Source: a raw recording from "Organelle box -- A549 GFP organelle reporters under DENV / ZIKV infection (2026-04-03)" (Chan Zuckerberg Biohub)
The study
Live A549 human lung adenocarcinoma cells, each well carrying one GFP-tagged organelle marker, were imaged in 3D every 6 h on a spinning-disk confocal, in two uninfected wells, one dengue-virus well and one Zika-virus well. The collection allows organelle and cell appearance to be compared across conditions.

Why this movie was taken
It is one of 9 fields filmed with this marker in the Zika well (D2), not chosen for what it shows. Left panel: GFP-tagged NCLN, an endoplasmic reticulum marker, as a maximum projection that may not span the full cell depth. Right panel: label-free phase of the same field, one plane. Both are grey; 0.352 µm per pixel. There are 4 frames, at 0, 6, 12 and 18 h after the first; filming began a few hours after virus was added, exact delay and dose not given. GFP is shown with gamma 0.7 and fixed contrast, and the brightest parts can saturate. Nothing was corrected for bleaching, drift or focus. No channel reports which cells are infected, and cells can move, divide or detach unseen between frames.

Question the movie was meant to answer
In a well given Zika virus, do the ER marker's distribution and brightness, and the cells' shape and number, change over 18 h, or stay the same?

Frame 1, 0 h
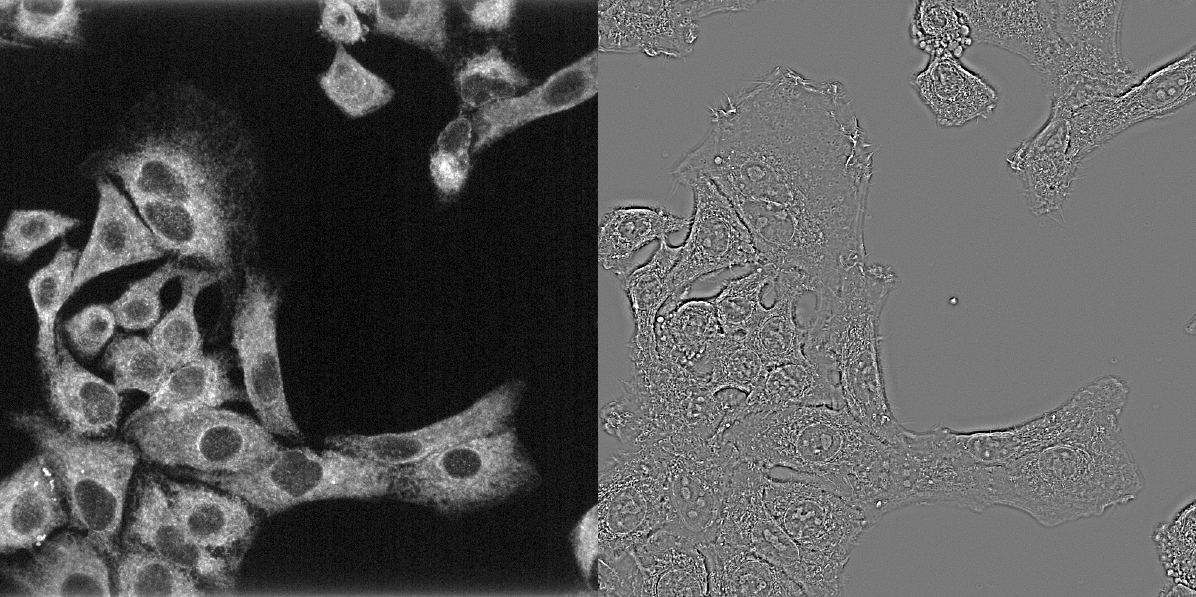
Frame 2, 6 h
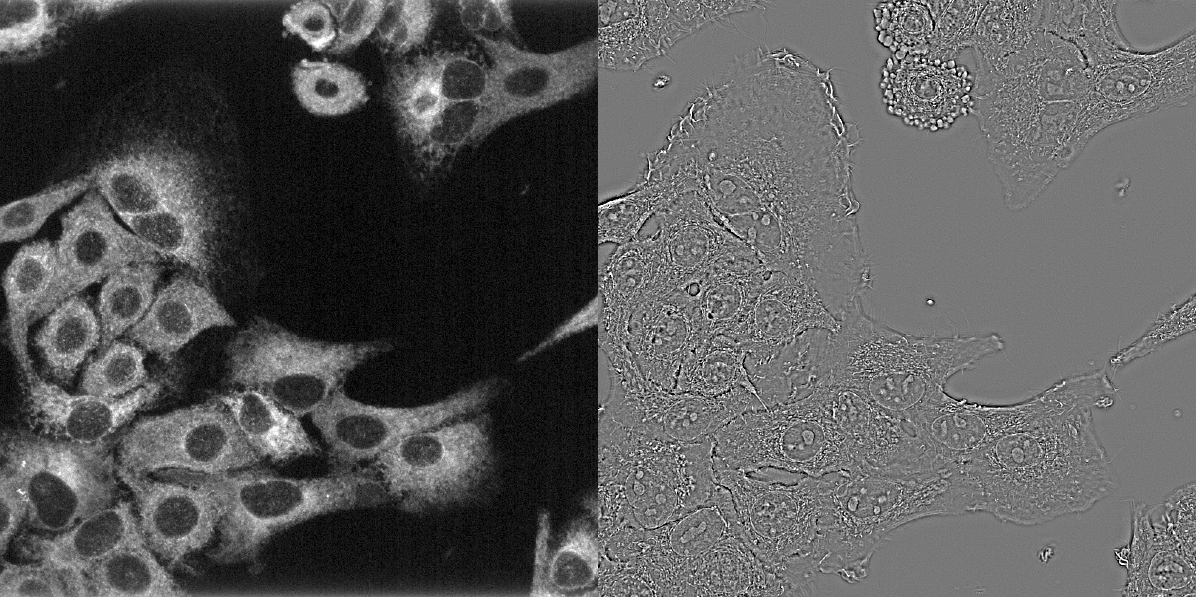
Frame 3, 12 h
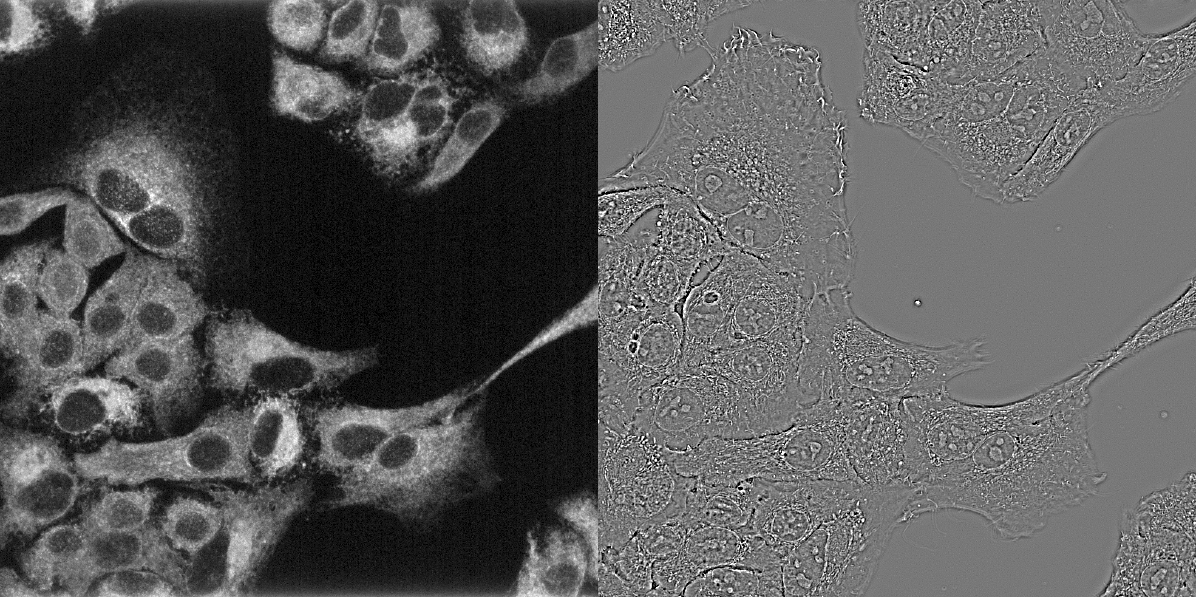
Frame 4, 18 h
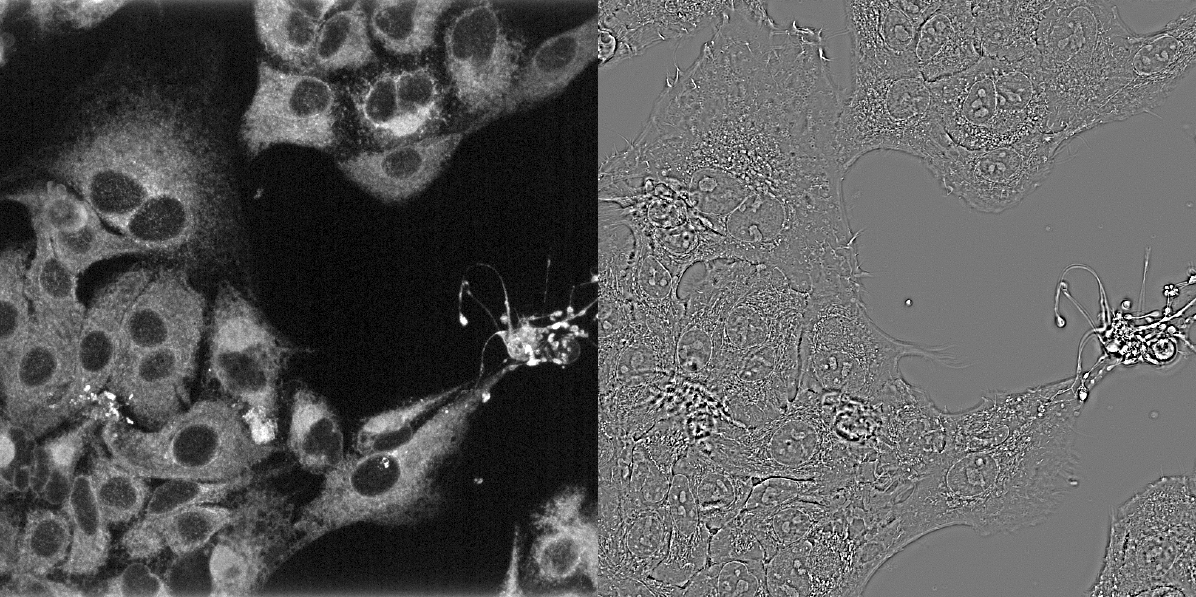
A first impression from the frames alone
Juxtanuclear ER mass goes from one-sided heap to hollow ring to filled crescent. Frames: NCLN is heaped at one nuclear pole at 0 h. At 6 h it is a bright ring with a dim core beside two nuclei, and at 12 and 18 h a dense patch or crescent cradled under paired nuclei with sparse, coarse ER around it. Knowledge: Zika can gather ER into a toroid around the centrosome that indents the nucleus (PMC8699624). Inference: the dim core may be the centrosome/Golgi zone, and its filling may be maturation of a replication compartment. Alternatives are ER crowding in a binucleate cell, or two overlapping cells. Identity across the 6 h gaps is likely, not proven. A mass already present at 0 h would be early for a one-cycle infection.

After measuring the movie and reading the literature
Membrane ring, later solid patch, beside paired nuclei
In one probable cell of a Zika-treated well, a ring of endoplasmic reticulum beside two touching nuclei at 6 h is followed by a solid patch in the same place at 12 and 18 h; the patch resembles a known Zika replication compartment, but no test shows that the cell was infected, and solid patches are also seen, less often, in uninfected wells.

Tests first: the claim needs a viral marker, a centrosome marker, z-stacks and finer time sampling. None can be run on these movies, so infection and cause are untested.

What is seen is one probable cell in one movie. At 6 h NCLN forms a ring against two touching nuclei. The rim (0.64) exceeds the core (0.27-0.30) in all 12 sectors, and the core is three times brighter than the nuclei, so it is ER-poor cytoplasm. A closed hole of 26-37 µm² exists at 0.5-0.6 of local peak but opens at higher thresholds. At 12 and 18 h a similar-sized patch lies between paired nuclei with no hole and sparse ER outside. Saturation is too small to explain this. The 0 h link fails: two neighbours each carry a heap, and either could be the later cell.

Does it repeat? The ring does not, in 5 other movies. Filled masses do: 14/54 Zika against 5/54 uninfected tiles at 12-18 h, and 8/54 against 1/54 at 0-6 h. But without this movie the later difference weakens to 8/36 against 5/54, p=0.13. An automatic measure gives 21 against 10 late and 20 against 13 early, so the Zika count does not grow with time, and one movie supplies 12 of the early 20. Scored control masses overlap the Zika ones in contrast and smoothness. A plain brightness count showed no separation, and control cells heap ER in bent nuclei. Only one Zika well exists, cells repeat among tiles, and I recognised some.

The best reading, at about 60%, is a Zika replication compartment. In fixed SNB19 cells Zika gathers ER beside a bean-shaped nucleus, toroidal in 60% and spherical in 19% at 24 h, with the centrosome in the core. In A549 cells vesicles cluster on one side at the microtubule-organising centre. In live HeLa cells ER clusters merge into a perinuclear compartment. Ordinary crowding in a cell with paired nuclei is the main rival, about 30%.

What is left as new is the order ring then filled patch in a single cell. The maximum projection could produce it: ER above or below could hide a core that is still there, and overlapping cells could draw a ring. I give true filling of a Zika toroid 10% as a new finding. The archive's z-stacks at 6, 12 and 18 h would decide the depth question; pericentrin and dsRNA stains, and a blinded count over the 34 NCLN fields, the cause. Dengue fields were not opened.

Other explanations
1) Ordinary juxtanuclear ER crowding in a binucleate or lobed-nucleus A549 cell, the hole being the normal Golgi/centrosome zone: about 30%. For: uninfected field 2_6 heaps ER in the bend of lobed nuclei at 6-18 h; 5 control tiles at 12-18 h meet the criterion, and their contrast (3.0-4.7) and smoothness (CV 0.11-0.14) overlap Zika tiles (3.1-6.7; 0.10-0.13). Against: controls are fewer. 2) Overlapping cells or projection making the ring: 10-15%. For: maximum projection, neighbours at 0 h. Against: rim grades into the cell's own ER; phase shows no border or vacuole at the hole (standard deviation 26.5 core, 28-29 rim), a weak test. 3) Hole still there but hidden by ER above or below at 12-18 h: about 40% as the reason it vanishes. 4) Different cells: about 50% for 0 to 6 h, about 15% for 6 to 18 h. 5) Saturation, noise or focus: under 5%. 6) Virus-unrelated ER stress or aggresome, or a well difference: about 5-10%. Rivals 2-4 concern the ring or sequence and are not exclusive of the others.

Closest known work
NEAREST: PMC8699624 (opened, passages): fixed SNB19 cells; ER more compact at 12 h, mature viroplasm beside a bean-shaped nucleus by 24 h, toroid 60% and sphere 19% of infected cells; the centrosome organises the toroid. Left as new: only the possible within-cell order ring then filled patch, in 1 cell. PMC13517270 (opened): centrosome in the RC core, sphere without it; discrete toroids consistent only for MR766 of the strains compared; strain unknown here. PMC13288479 (opened): ZIKV/WNV vesicles cluster on one side at the MTOC in A549; same cell line, fixed. PMC10754076 (opened): live ER in ZIKV-infected HeLa; clusters merge into perinuclear compartments between about 16 and 28 hpi, ER elsewhere sparser; not described as ring filling. PMC9640912 (opened): live DENV, perinuclear ER signal rises. PMC7708840 (not opened; abstract): dense central ER matrix in ZIKV. Last targeted search for ring filling found nothing closer.

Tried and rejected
Brightness threshold for masses did not separate Zika from uninfected. First ring detector was dominated by ordinary nuclei and missed the index ring in its top 40; discarded. Revised detector found the index ring at rank 6 counted from 0 of 143; of the 6 hits above it, 3 are uninfected and 3 Zika, and by eye the top-40 others are nuclei, rounded cells, borders, debris or small holes; these were judged by eye with labels visible, so fainter rings are not excluded. First ring profile was off centre, replaced by a check. My earlier statement that no control mass looked as dense and smooth is withdrawn as a discriminator, because the measured ranges overlap. Automatic tile measures differ at 12-18 h (peak, area, solidity, contrast, smoothness) but at 0-6 h only area does (p=0.017; others p 0.12-0.96). Cell fusion between 0 and 6 h: no evidence, not claimed.

